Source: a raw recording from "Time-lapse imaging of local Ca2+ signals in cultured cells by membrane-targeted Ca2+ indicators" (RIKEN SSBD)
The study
Spontaneous Ca2+ signals were imaged in dissociated rat cultures with indicators anchored to the plasma membrane (Lck) or the cytosolic face of the ER (OER). One hippocampal and one cortical astrocyte were each recorded with Lck-RCaMP2, then OER-GCaMP6f; a neuron was recorded with Lck-GCaMP6f.

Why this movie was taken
It is the ER-targeted recording of the hippocampal astrocyte, in a neuron-astrocyte mixed culture co-transfected with both indicators. Only OER-GCaMP6f is shown; it brightens with Ca2+ next to the ER, not in its lumen, and can also detect Ca2+ diffusing from elsewhere. The Lck-RCaMP2 recording began 4 min earlier, so the two are not simultaneous. No stimulus. 242 frames, about 0.5 s apart, 0 to 120.3 s; 0.263 µm/pixel; the fifth frame is a black placeholder. Left: background-subtracted fluorescence, gamma 0.7, not bleach-corrected. Right: same field, smoothed dF/F (black-red-yellow-white, 0.03 to 0.94) against a running median of about 40 s; amplitudes are understated, decreases and slow changes do not show, and fine speckle is noise. No motion correction, so small movements can give spots.

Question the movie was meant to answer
Does Ca2+ near the ER change in this unstimulated astrocyte, and if so where, when and how far?

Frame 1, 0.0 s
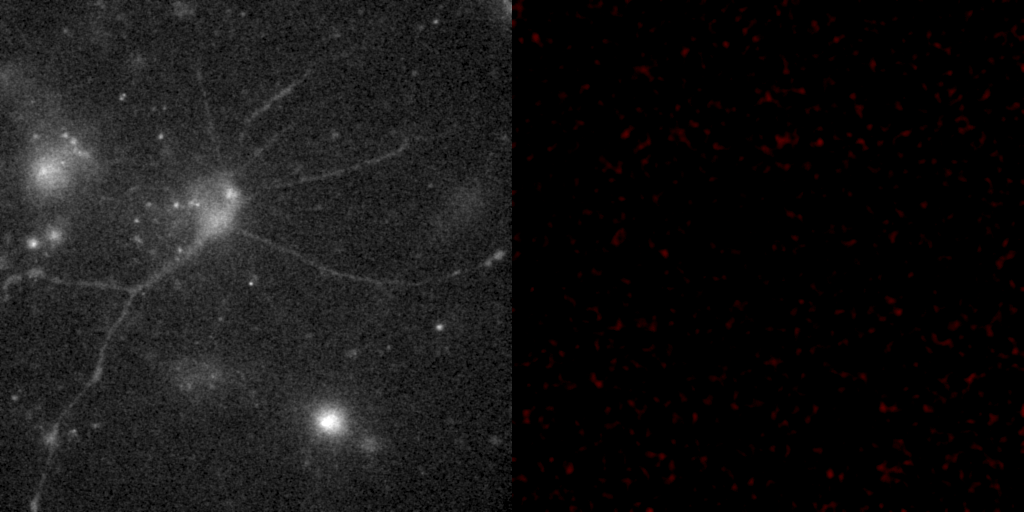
The astrocyte is at rest as the recording opens, with no organised Ca2+ rise near its ER. OER-GCaMP6f outlines a compact soma, a thick process that forks, and several finer processes radiating from the other side, so indicator-bearing ER probably extends well into the arbor. That baseline brightness reflects how much ER and indicator lies in each place as well as Ca2+, so the brighter soma need not hold more Ca2+. The dF/F map has only weak speckle scattered across the field, including empty background, and none of it traces the soma or a process.

In astrocytes generally, transmitters acting on Gq-coupled receptors generate IP3, which opens IP3 receptors (largely type 2) on the ER. Released Ca2+ promotes further opening, so a local event can spread, until channel inactivation and SERCA pumping end it; store-operated entry helps refill the ER. Ca2+ entering through the plasma membrane can also reach the ER surface, so this sensor alone cannot prove release.

With no stimulus added, any signal would come from the cell itself or from ongoing activity in the mixed culture. The recording tests whether such events arise, in which compartment, and whether they stay local or travel. The rounded, blurred bright bodies nearby are probably other cells or debris out of focus.

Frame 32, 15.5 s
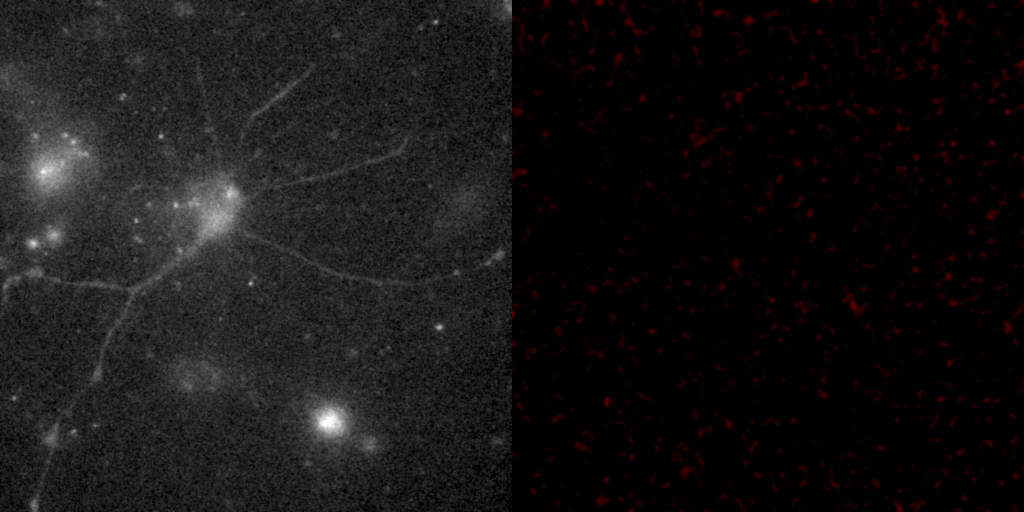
The astrocyte produced two brief, local Ca2+ rises near its ER, both far out in its processes, and was back at rest by about 9.5 s. Between 2.5 and 3.0 s OER-GCaMP6f jumped to saturation at the far end of the lower branch of the forked process. The signal reached about 16 µm somaward by 3.5-4.0 s, then shrank back and was gone by 6.0 s. At 5.5 s the beaded end of the long thin process on the opposite side began to brighten; its adjacent swellings peaked together at 7.0 s and faded by about 9 s. A separate swelling some 10 µm farther in glowed weakly at 8.0-8.5 s, with a dim link between.

The soma and the proximal processes showed no rise, so the second event was probably not a wave relayed through the cell body; each distal segment seems to act as its own compartment. Small clusters of IP3 receptors could have opened, with SERCA and extrusion clearing the Ca2+ within seconds, but brief entry through the plasma membrane would fit too. Both sites lie at or near the field edge, so either event may have begun outside it.

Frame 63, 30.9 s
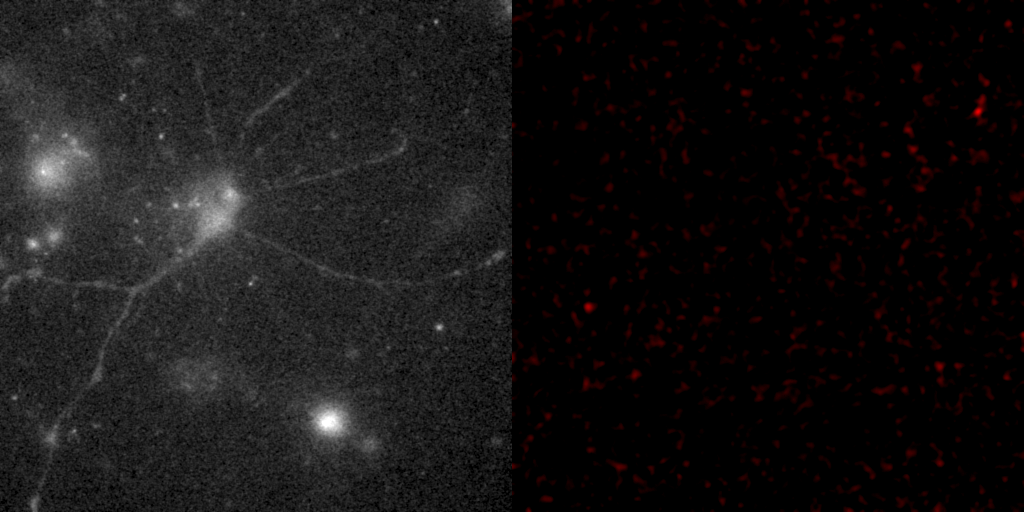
The astrocyte produced a string of local Ca2+ rises near its ER, now closer to the soma as well as far out. From 16.0 to 18.0 s OER-GCaMP6f lit a compact spot near the field edge, where fine processes meet beside a neighbouring labelled body, so its owner is uncertain. Below the soma a spot flickered from 16.0 s, and at 18.5-19.5 s a fine process there, barely visible at rest, lit along about 13 µm. A short stretch of the upper branch followed at 19.5-21.0 s, its peak shifting a few µm outward. At 25.0 s the fork and the far end of the lower branch brightened in the same frame; the fork signal extended a little way into all three arms, and both were over by about 27 s. The soma showed no rise.

The branch end also fired at 3.0 s, which suggests a hot spot, perhaps with clustered IP3 receptors or a nearby active input. The lower branch between it and the fork, over 50 µm, stayed dark in every frame, so the two fired separately; their shared onset could reflect common input or coincidence. Repeated clearance within seconds fits SERCA and extrusion confining each rise.

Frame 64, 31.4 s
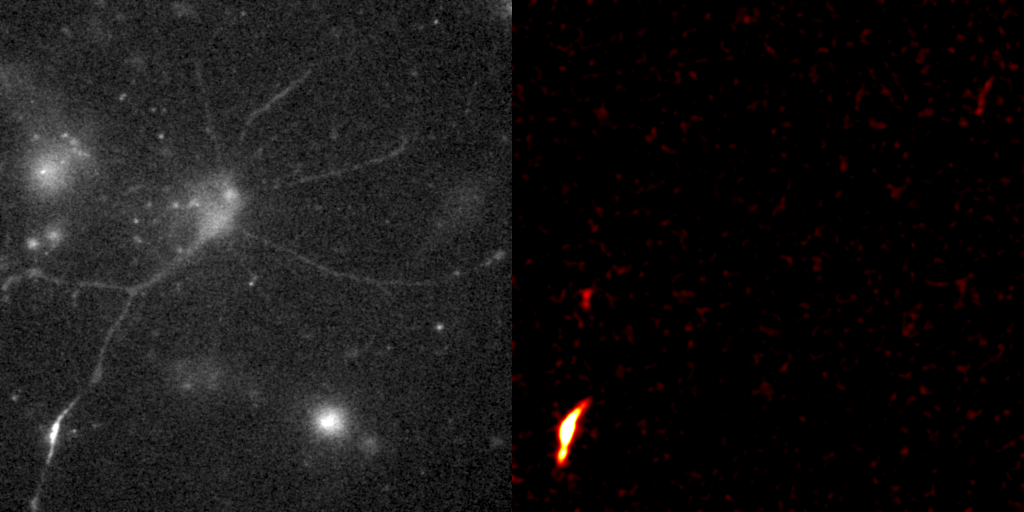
The astrocyte has fired a large, abrupt Ca2+ rise near its ER in the distal lower branch. OER-GCaMP6f went from rest to very bright within one 0.5 s interval along about 15-20 µm, saturating the dF/F map. The rise is strongest over a swelling that was quiet at 30.9 s and tapers both ways, while the branch end at the field edge, the fork and the soma stay quiet. This event therefore probably began within the field, perhaps at the swelling, rather than arriving from outside.

Filling that length so fast suggests regenerative release from neighbouring IP3 receptor clusters, or near-simultaneous Ca2+ entry along the segment; one frame cannot give an origin or direction. It lies just somaward of the earlier hot spot, so this distal stretch probably holds several excitable sites. A weak signal beside a fine offshoot of the upper branch, near a faint spot at 30.9 s, could be a small local rise but is close to noise.

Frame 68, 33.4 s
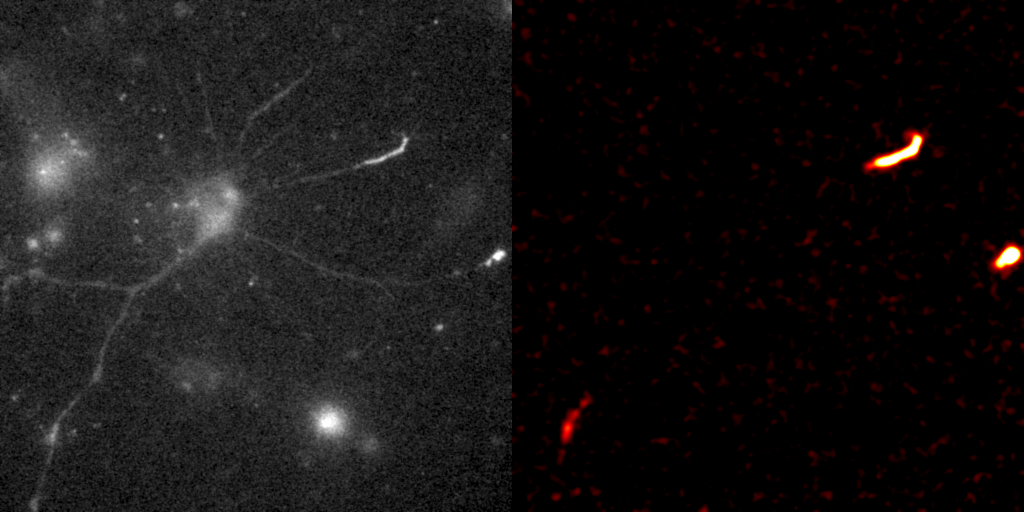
The astrocyte has launched two new Ca2+ rises near its ER, in separate distal processes, while the lower-branch rise subsides. Both began at about 32.9 s. At the bend of one thin radiating process (the bent tip), OER-GCaMP6f lit roughly 8 µm, then extended about 10 µm somaward within 0.5 s, an apparent speed near 20 µm/s. Such directed growth fits regenerative release passing between IP3 receptor clusters, although a staggered entry is possible. The process does not end at the bend: the membrane-marker recording of this cell traces a thin filament onward toward a neighbouring labelled body. A spot some 14 µm out along it brightened at 31.9-32.4 s, so a trigger from beyond the bend is possible, though the stretch between stayed dark. The beaded end of the long process, active at 5.5-9 s, fired again, making it a second repeating site.

Quiet intervening stretches and soma argue against a wave through the cell body. Near-synchrony could reflect shared transmitter input or coincidence.

The lower-branch rise spread slightly both ways by 31.9 s, then faded to a weak remnant by 33.4 s, consistent with SERCA uptake and extrusion. The weak signal by the upper-branch offshoot persisted to 32.4 s, so it is more probably a small real rise than noise.

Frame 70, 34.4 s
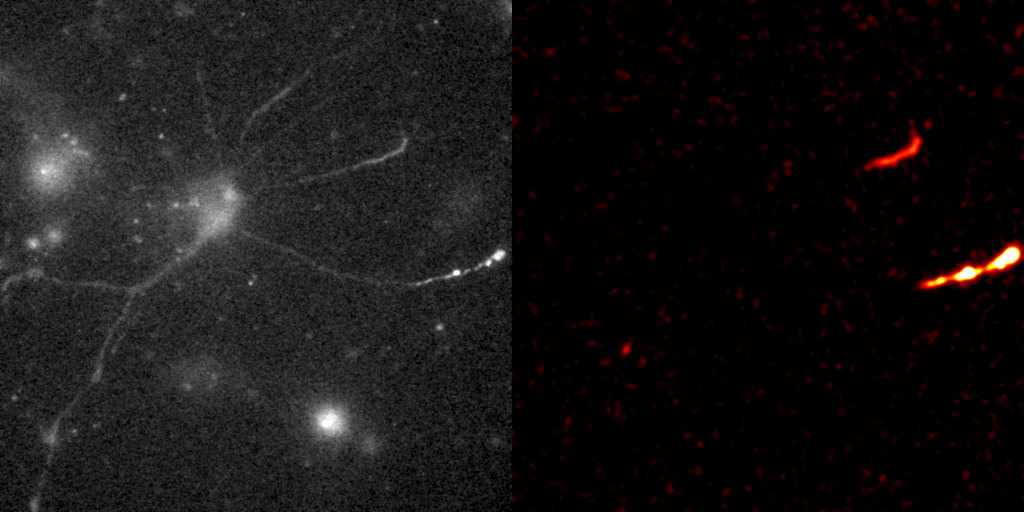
The astrocyte is now spreading a Ca2+ rise near its ER somaward along the beaded process, while the bent-tip event dies away in place. OER-GCaMP6f at the beaded end grew from about 8 to 22 µm by 33.9 s, then to nearly 28 µm by 34.4 s, so the front slowed from roughly 30 to 10 µm/s. Such reach, with the distal beads still saturated, fits regenerative release relayed between IP3 receptor clusters better than diffusion from one source. A swelling inside the new stretch lit more strongly than the links beside it, so swellings may act as relay sites. The wave could have entered from beyond the field edge, and the proximal process and soma remain quiet.

The bent tip dimmed along its whole length without extending further, which fits distributed SERCA uptake and extrusion. The lower-branch remnant has gone; a tiny spot beside that branch, present in two frames, remains uncertain.

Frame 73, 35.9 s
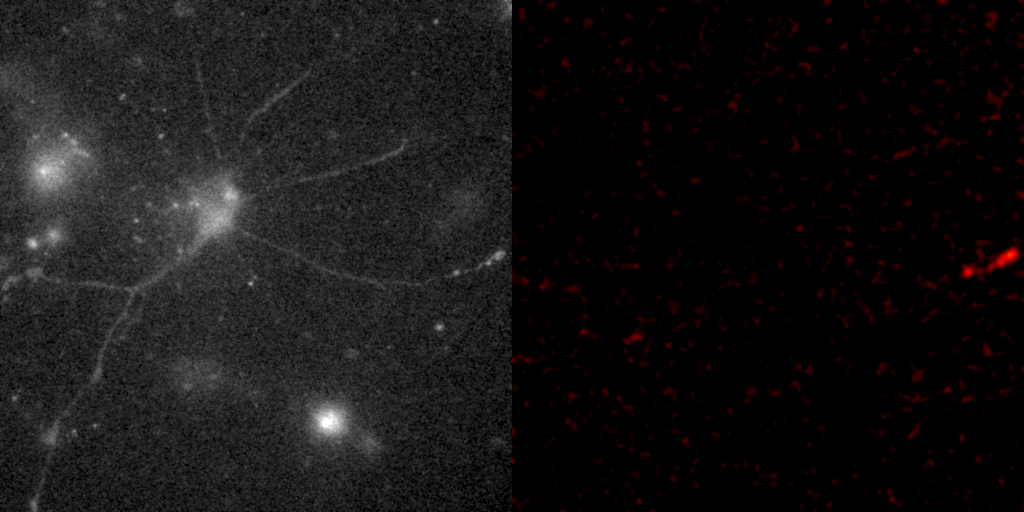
The astrocyte has halted the wave in its beaded process and is clearing Ca2+ from the ER surface there. The front held near its 34.4 s limit, roughly 45 µm short of the soma, while OER-GCaMP6f dimmed along the whole stretch. By 35.9 s only the outer beads remained weakly active, and the stretch invaded last was already quiet. Release at the front was probably too small to recruit the next IP3 receptor clusters, perhaps because local IP3 was low. Swellings outlasted the links between them, which could mean more ER and release there, but larger rises also take longer to sink into noise.

The bent tip was essentially at baseline by 35.4 s, about 2.5 s after onset, again consistent with SERCA uptake and extrusion.

The spot beside the lower branch brightened at 34.9 s, gained a neighbour 3-4 µm away, then faded. It lies along a faint side strand, so a small Ca2+ rise is now more likely, though a moving particle remains possible.

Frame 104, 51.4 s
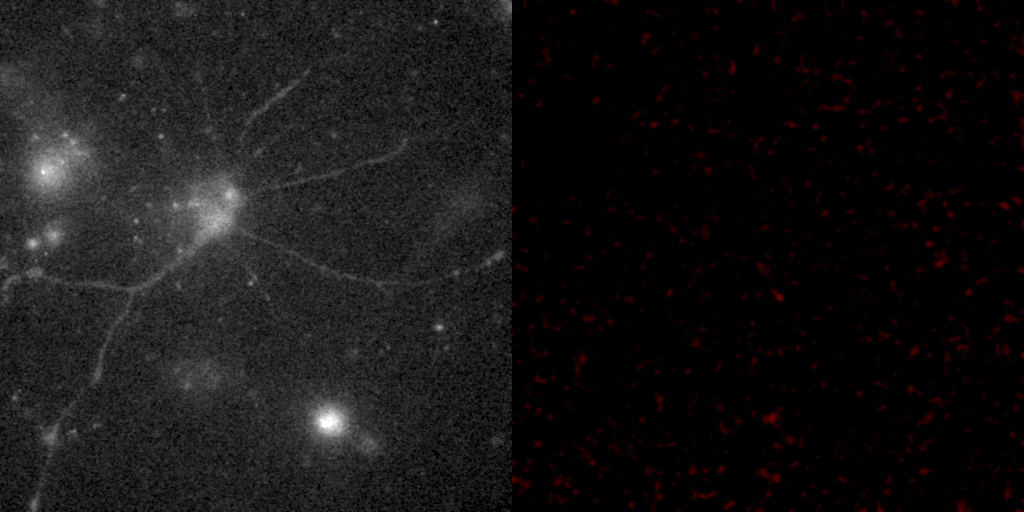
The astrocyte has gone from a burst of activity to a few small, brief local Ca2+ rises near its ER. The beaded process was quiet by 36.4 s, and a swelling on the upper branch brightened weakly over about 3 µm at 37.4-37.9 s. No organised rise then appeared for about 7 s. Depleted stores or inactivated IP3 receptors might explain the lull, but so could chance or less input.

At 45.4 s OER-GCaMP6f began to brighten in the middle of the long process. Within 0.5 s the signal covered about 13 µm, growing mostly somaward, and by 46.9 s it was gone. This stretch lies well somaward of where the wave stopped, and the beads and soma were quiet, so it can probably respond on its own. A faint spot at the base of an upper process lasted only the 46.4 s frame and is near noise.

The fine process below the soma brightened weakly over about 5 µm at 50.4-50.9 s and was fading by 51.4 s. Because it also lit at 18.5-19.5 s, a small Ca2+ rise explains its brief appearance better than refocusing.

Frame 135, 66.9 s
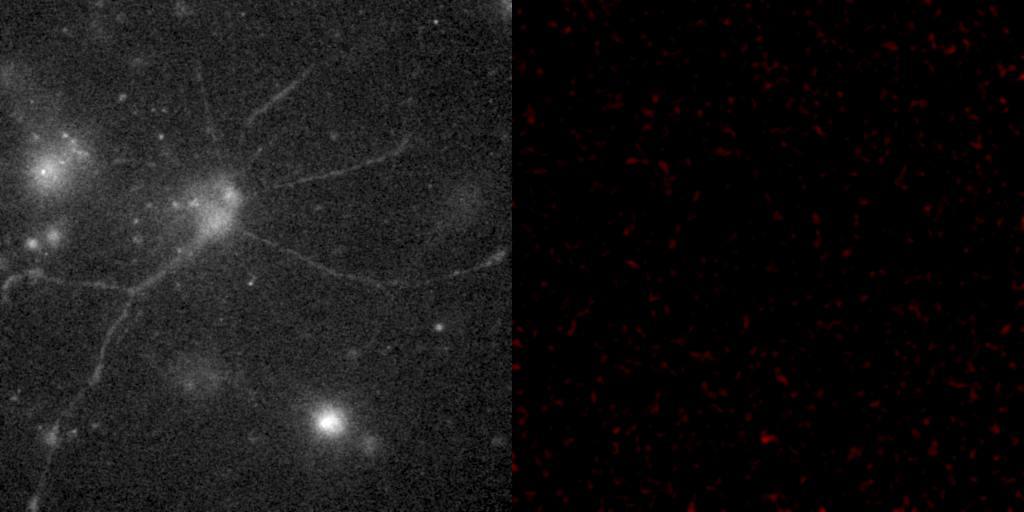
The astrocyte was quiet for most of this interval but fired three small Ca2+ rises near its ER, all in fine processes. At 59.9 s OER-GCaMP6f brightened at two sites on opposite sides of the soma in the same frame: a spot about 4-5 µm across on a short thin process, and about 6 µm of a fine offshoot between soma and upper branch. Both faded by about 62 s. A third spot, some 5 µm across, rose in the fine arbor near the soma at 65.4 s, peaked strongly at 65.9 s and was gone by 66.9 s. The first two lie on processes in the membrane-marker recording of this cell, and the third lies within its fine mesh. Each stayed in place, so small Ca2+ rises are likelier than moving particles. In brain slices, many spontaneous astrocyte signals are similarly confined to swellings of thin processes [PMC7170846].

The soma, the fork and the sites that had fired strongly were silent, so activity became sparser and smaller rather than stopping. The longest gap between clear events was about 13 s, ending at 59.9 s. Less transmitter input, lower IP3, depleted stores or chance could each explain it, and the sensor cannot separate them. A weak spot near the rounded body crept several µm, so that one is probably a drifting particle.

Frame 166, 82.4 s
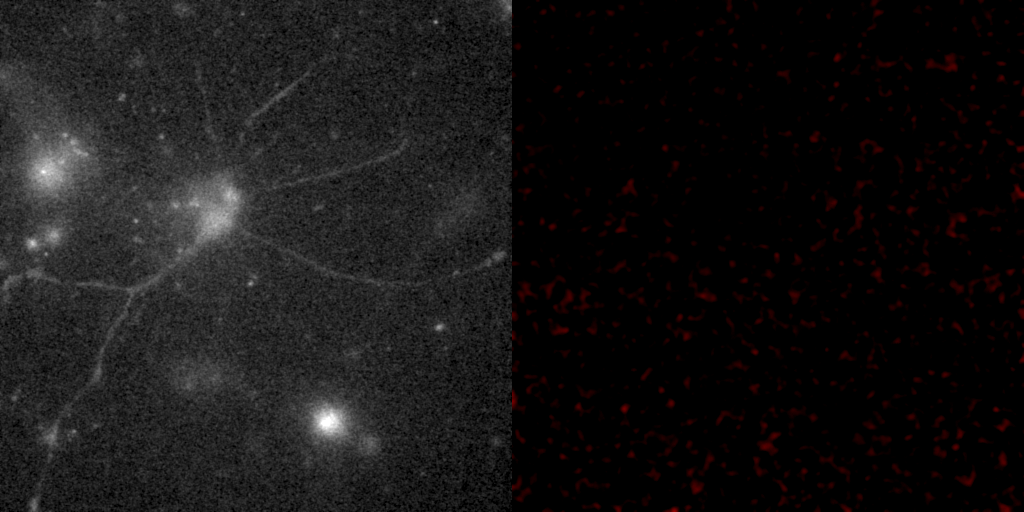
The astrocyte has come out of its quiet spell with a run of local Ca2+ rises near its ER that visited at least five processes in about 12 s. At 68.4 s OER-GCaMP6f saturated the middle of the bent-tip process, spreading to some 17 µm by 68.9 s. Two fixed spots on the thin filament beyond the bend also flashed between 68.4 and 71.4 s. At 70.4 s a neighbouring process, barely visible at rest, lit along about 16 µm in a beaded pattern until 71.9 s. A side branch of the long process brightened near its root at 71.4 s. At 72.9 s the middle of the long process and the end of the fine process below the soma fired in the same frame, and activity in the long process then appeared about 17 µm farther somaward at 73.9-75.4 s. A weak rise between those two stretches came at 76.9 s. Finally the far end of the side branch fired strongly at 77.4-79.9 s, and the cell was quiet by 82.4 s.

Proximal ER can therefore support local signals. The gap between the two stretches of the long process stayed near baseline, so a jump between excitable sites or separate firing fits better than a continuous wave. With no rise in the soma, a relay through it is unlikely. The clustering could reflect shared transmitter input or chance. The lower-branch and beaded ends stayed silent, so activity did not return uniformly. Rapid clearance fits SERCA and extrusion, but brief Ca2+ entry remains possible as the source.

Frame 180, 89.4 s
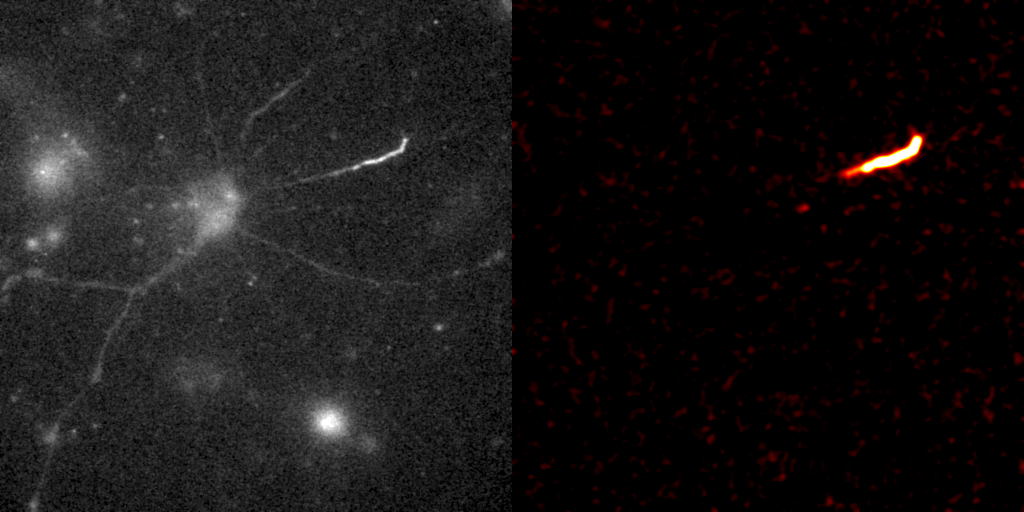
The astrocyte has fired a strong, abrupt Ca2+ rise near its ER in the bent-tip process after about 8 s near rest. A small OER-GCaMP6f spot appeared at 88.4 s some 12 µm somaward of the bend and covered about 8 µm by 88.9 s. By 89.4 s the signal spanned about 24 µm, saturating the dF/F map over the outer 16 µm or so, and was brightest near the place that lit first. The rise therefore began partway along the process and spread both ways, out to the bend and roughly 10 µm toward the soma in 0.5 s. The inner end stops some 20 µm short of the soma, which is quiet like the other processes.

This stretch fired at 32.9-33.4 s, when the bend lit first; it is excitable again after almost a minute, and the starting site can evidently shift. The small seed could be one IP3 receptor cluster opening, with recruitment of neighbouring clusters explaining the fast two-way spread; near-simultaneous Ca2+ entry along the segment remains possible.

A weak spot at 89.4 s lies on the short thin process that fired at 59.9 s. It is too brief and faint to interpret.

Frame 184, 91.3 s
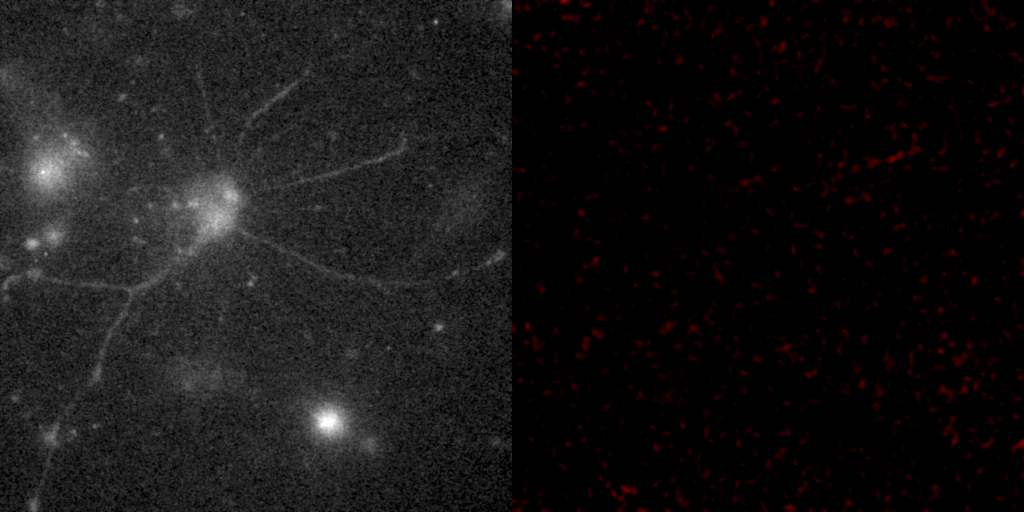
The astrocyte has spread its bent-tip Ca2+ rise a little farther somaward, then stopped and cleared it within about 2 s. The inner front of the OER-GCaMP6f signal advanced about 5 µm by 89.9 s and only 1-2 µm more by 90.3 s, so it slowed from about 10 to 3 µm/s. The rise reached some 30 µm in all but stayed roughly 15 µm short of the quiet soma. Its outer edge held at the bend throughout. This is the inner arm of a rise that began partway along the process, so both arms ended within it.

At 89.9 s a second peak rose about 6 µm behind the inner front, separated from the main signal by a dimmer stretch. That fits IP3 receptor clusters recruited along the way better than Ca2+ diffusing from the middle, although staggered entry remains possible. The slowing resembles the halted wave in the beaded process, so release probably weakened until it could not recruit the next cluster.

Both active stretches dimmed together by 90.8 s and only a faint outer trace was left at 91.3 s, consistent with distributed SERCA uptake and extrusion.

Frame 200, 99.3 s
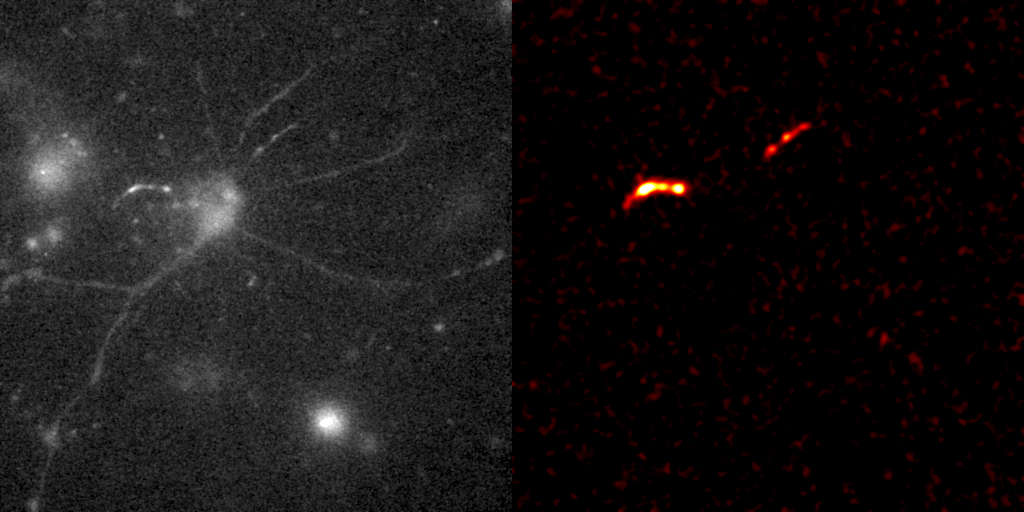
The astrocyte has fired two new Ca2+ rises near its ER, in fine processes on opposite sides of a quiet soma, after several seconds near rest. Both sites were silent at 98.3 s and both were lit at 98.8 s. In a strand close to the soma, barely visible at rest, OER-GCaMP6f first covered about 9 µm of the outer part; by 99.3 s it spanned about 18 µm and a second peak had appeared at the somaward end. The process beside the bent-tip one, the same that lit at 70.4 s, began over about 8 µm and gained a bead on its somaward side by 99.3 s, reaching about 14 µm. Separate peaks added in turn fit several IP3 receptor clusters opening one after another, mainly toward the soma, although local Ca2+ entry remains possible.

With the soma dark, a relay through it is unlikely; the shared onset recalls 25.0, 32.9, 59.9 and 72.9 s and could reflect shared transmitter input or coincidence. The strand probably belongs to this cell, but its junction with the soma is not resolved.

A small, strong rise about 6 µm long at the base of an upper process peaked at 93.3 s, weakened by 93.8 s and was gone by 94.3 s.

